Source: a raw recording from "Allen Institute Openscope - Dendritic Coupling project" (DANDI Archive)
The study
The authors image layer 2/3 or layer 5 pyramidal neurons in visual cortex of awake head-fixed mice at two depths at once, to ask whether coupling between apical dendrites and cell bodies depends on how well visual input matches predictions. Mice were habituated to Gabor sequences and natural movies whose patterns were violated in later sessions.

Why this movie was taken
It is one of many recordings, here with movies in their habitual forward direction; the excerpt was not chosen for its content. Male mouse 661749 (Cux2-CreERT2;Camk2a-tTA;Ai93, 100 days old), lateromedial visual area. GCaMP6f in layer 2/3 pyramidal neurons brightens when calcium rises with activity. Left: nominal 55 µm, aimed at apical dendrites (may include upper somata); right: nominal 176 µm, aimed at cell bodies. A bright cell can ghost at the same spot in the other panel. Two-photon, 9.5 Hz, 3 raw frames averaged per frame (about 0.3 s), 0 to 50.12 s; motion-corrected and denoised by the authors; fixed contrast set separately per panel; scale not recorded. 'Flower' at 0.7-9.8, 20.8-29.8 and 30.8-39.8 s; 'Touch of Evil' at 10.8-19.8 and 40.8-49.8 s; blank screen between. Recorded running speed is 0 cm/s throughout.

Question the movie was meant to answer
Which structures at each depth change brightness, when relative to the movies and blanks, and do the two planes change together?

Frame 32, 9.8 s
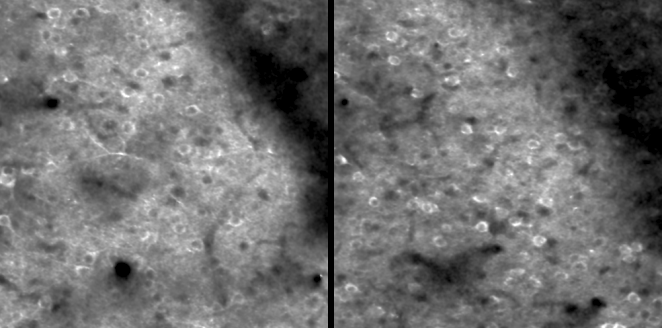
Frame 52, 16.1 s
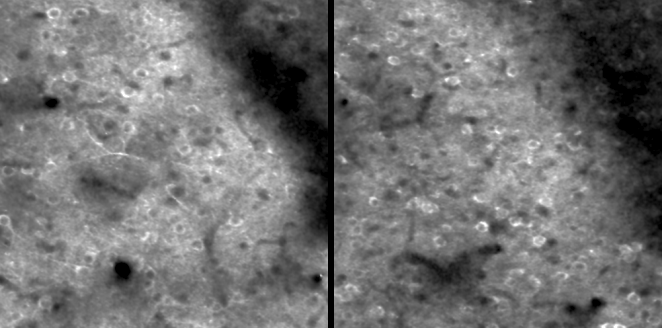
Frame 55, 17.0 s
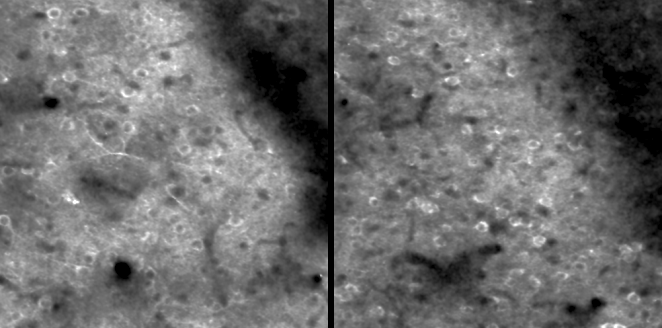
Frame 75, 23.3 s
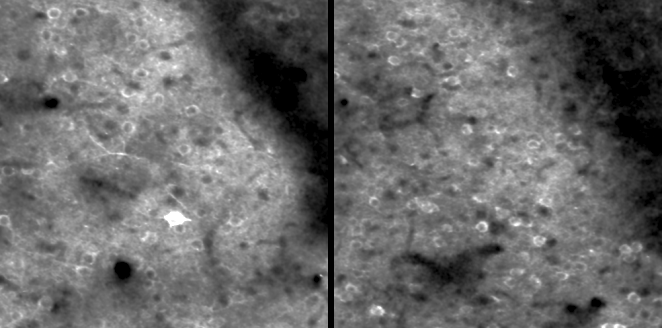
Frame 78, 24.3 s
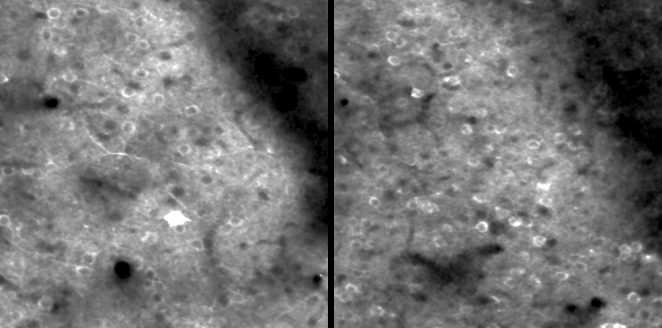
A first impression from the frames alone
One upper layer 2/3 neuron fires as every 'Flower' showing ends, but not as 'Touch of Evil' ends. Seen: the soma brightens around all three 'Flower' endings (peaks near 10.1, 30.3 and 40.3 s; in the third it goes from inconspicuous to saturated by 40.0 s). It is dim at the 19.8 s 'Touch of Evil' ending and in the single frame after the second one. Established: cortical neurons can respond to stimulus offset, and GCaMP6f adds a lag. Inference: a generic screen-off response should follow both movies, so the cell may prefer the last 'Flower' scene, respond to luminance or contrast change from that final frame, or signal that a learned sequence has ended. The last option would matter most for a prediction study, but the movie does not separate them. The first frame of the rise falls almost on the offset, so it could begin slightly before it.

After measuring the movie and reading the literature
Neuron brightens as one movie ends, not another
In one resting mouse, a single nerve cell in a higher visual area brightened around the end of 3 of 3 showings of a 'Flower' clip and at no other time in 50 seconds, but not after the one fully recorded ending of another clip; whether the last image or its disappearance drives it cannot be told.

The cause cannot be settled with these files: unaveraged undenoised frames, the final Flower images and altered Flower endings are all missing. The observation itself holds. One shallow soma brightens around 3 of 3 Flower endings and in no other frame above four sigma. It stays flat for nearly 2 s after the one complete Touch of Evil ending. The second is cut off within 0.3-0.6 s, so the contrast is 3 endings against 1.

Could processing have made it? Not the peaks: there is no image shift, no repeated frame, little saturation and almost no copy in the deep panel. Denoising and three-frame averaging do blur the onset. They probably explain the slow skirts about 3 s either side of each peak, since 13 other isolated events share them. The ramp is therefore not anticipation. Display contrast was inverted by formula for measurement. The excerpt is 50 s of a much longer recording, which limits every count.

What drives the cell? Half-rise comes 0.07-0.26 s after the end, but 20% crossings run from 0.11 s before to 0.12 s after. Given visual and indicator delays, either the last images or their removal would fit. An image-dependent offset response would need no learning. A measurement goes against making the ending special: 8 of 102 spots are locked to some phase of all three Flower showings, so that one phase falls just after the end is about an even chance. Flower locking is real; 'end detection' is not shown. The response occurs whether Flower or Touch of Evil follows, and running is zero, but eye movements are unknown.

Other evidence against a strong claim: at the strictest threshold the target itself fails, because its first response is smaller. A faint soma-shaped rise before the second Touch of Evil ending exceeds all 159 dim-region comparisons but lies within the panel-wide spread (9.9%), so a weak or late event after the clip remains possible. In two other movies with two Flower showings, 0 of 150 and 0 of 245 spots are Flower-ending-only. In V1 of the same mouse one cell is active around every blank, whichever movie came before: a less selective relative. The target cannot be found the next day.

The nearest opened paper, PMC10192216, reports offset transients in the same imaging programme for other stimuli; PMC8397750 describes precise movie-locked episodes in V1. No paper on this dandiset was found. What remains as new is one example cell, without a tested mechanism.

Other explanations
(a) Last Flower images, about 45%: see best explanation. For: other Flower-locked spots sit at fixed phases within the movie. Against: most of the rise follows the end.
(b) Learned end-of-sequence or prediction signal, about 3%. No evidence of its own; same timing as the others; test unavailable.
(c) Generic blank, arousal or eye-movement response, about 3%. Against: silent for nearly 2 s after Touch of Evil 1; only 2, 1 and 3 of 102 spots rise at the Flower endings, target included; running zero. Pupil and eye movements not supplied; a second Touch of Evil ending is truncated.
(d) Coincidence or artefact, about 2%. Motion, duplication, saturation and crosstalk checked.
Anticipatory ramp over the last 3 s: not supported, since a similar skirt surrounds 13 other isolated events.

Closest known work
Nearest opened: PMC10192216 (keywords). Same: calcium transients aligned to stimulus offset in mouse visual cortex, same programme. Differs: averages over ROIs, Gabors and visual flow. What is left as new: only one LM cell whose ending response distinguishes two natural movies, on 3 against 1 complete endings.
PMC8397750 (keywords): V1 cells fire in sparse, precisely timed episodes of a repeated Touch of Evil clip, with gain varying over weeks. Same: one reproducible moment. Differs: V1; no ending result in passages read.
PMC10619982 (keywords): movie-fields; summed visual firing higher where successive frames are less alike. Differs: electrophysiology, within-movie.
PMC7237886 (keywords): V1 before, during and after repeated gratings; passages read give methods only.
PMC10860604: opened, no keyword match.
PMC11015011 (abstract only): neurons inactivated by stimuli; different.

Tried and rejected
- Anticipation over the last 3 s: rejected; pedestal shared by 13 other isolated events. That the denoiser looks about 3 s either way is my inference; a search for its paper failed.
- Ghost, motion, saturation: rejected.
- Population offset event: rejected, 1-3 of 102 spots per Flower ending.
- Same cell next day: not found.
- Flower-ending-only spots elsewhere: 0 of 150 and 0 of 245; the same test finds the target here at two of three thresholds.
- Onset timing to choose offset or final image: run, undecided.
- Touch of Evil 2 pre-ending rise: local null says unusual, whole-panel null says not; unresolved.

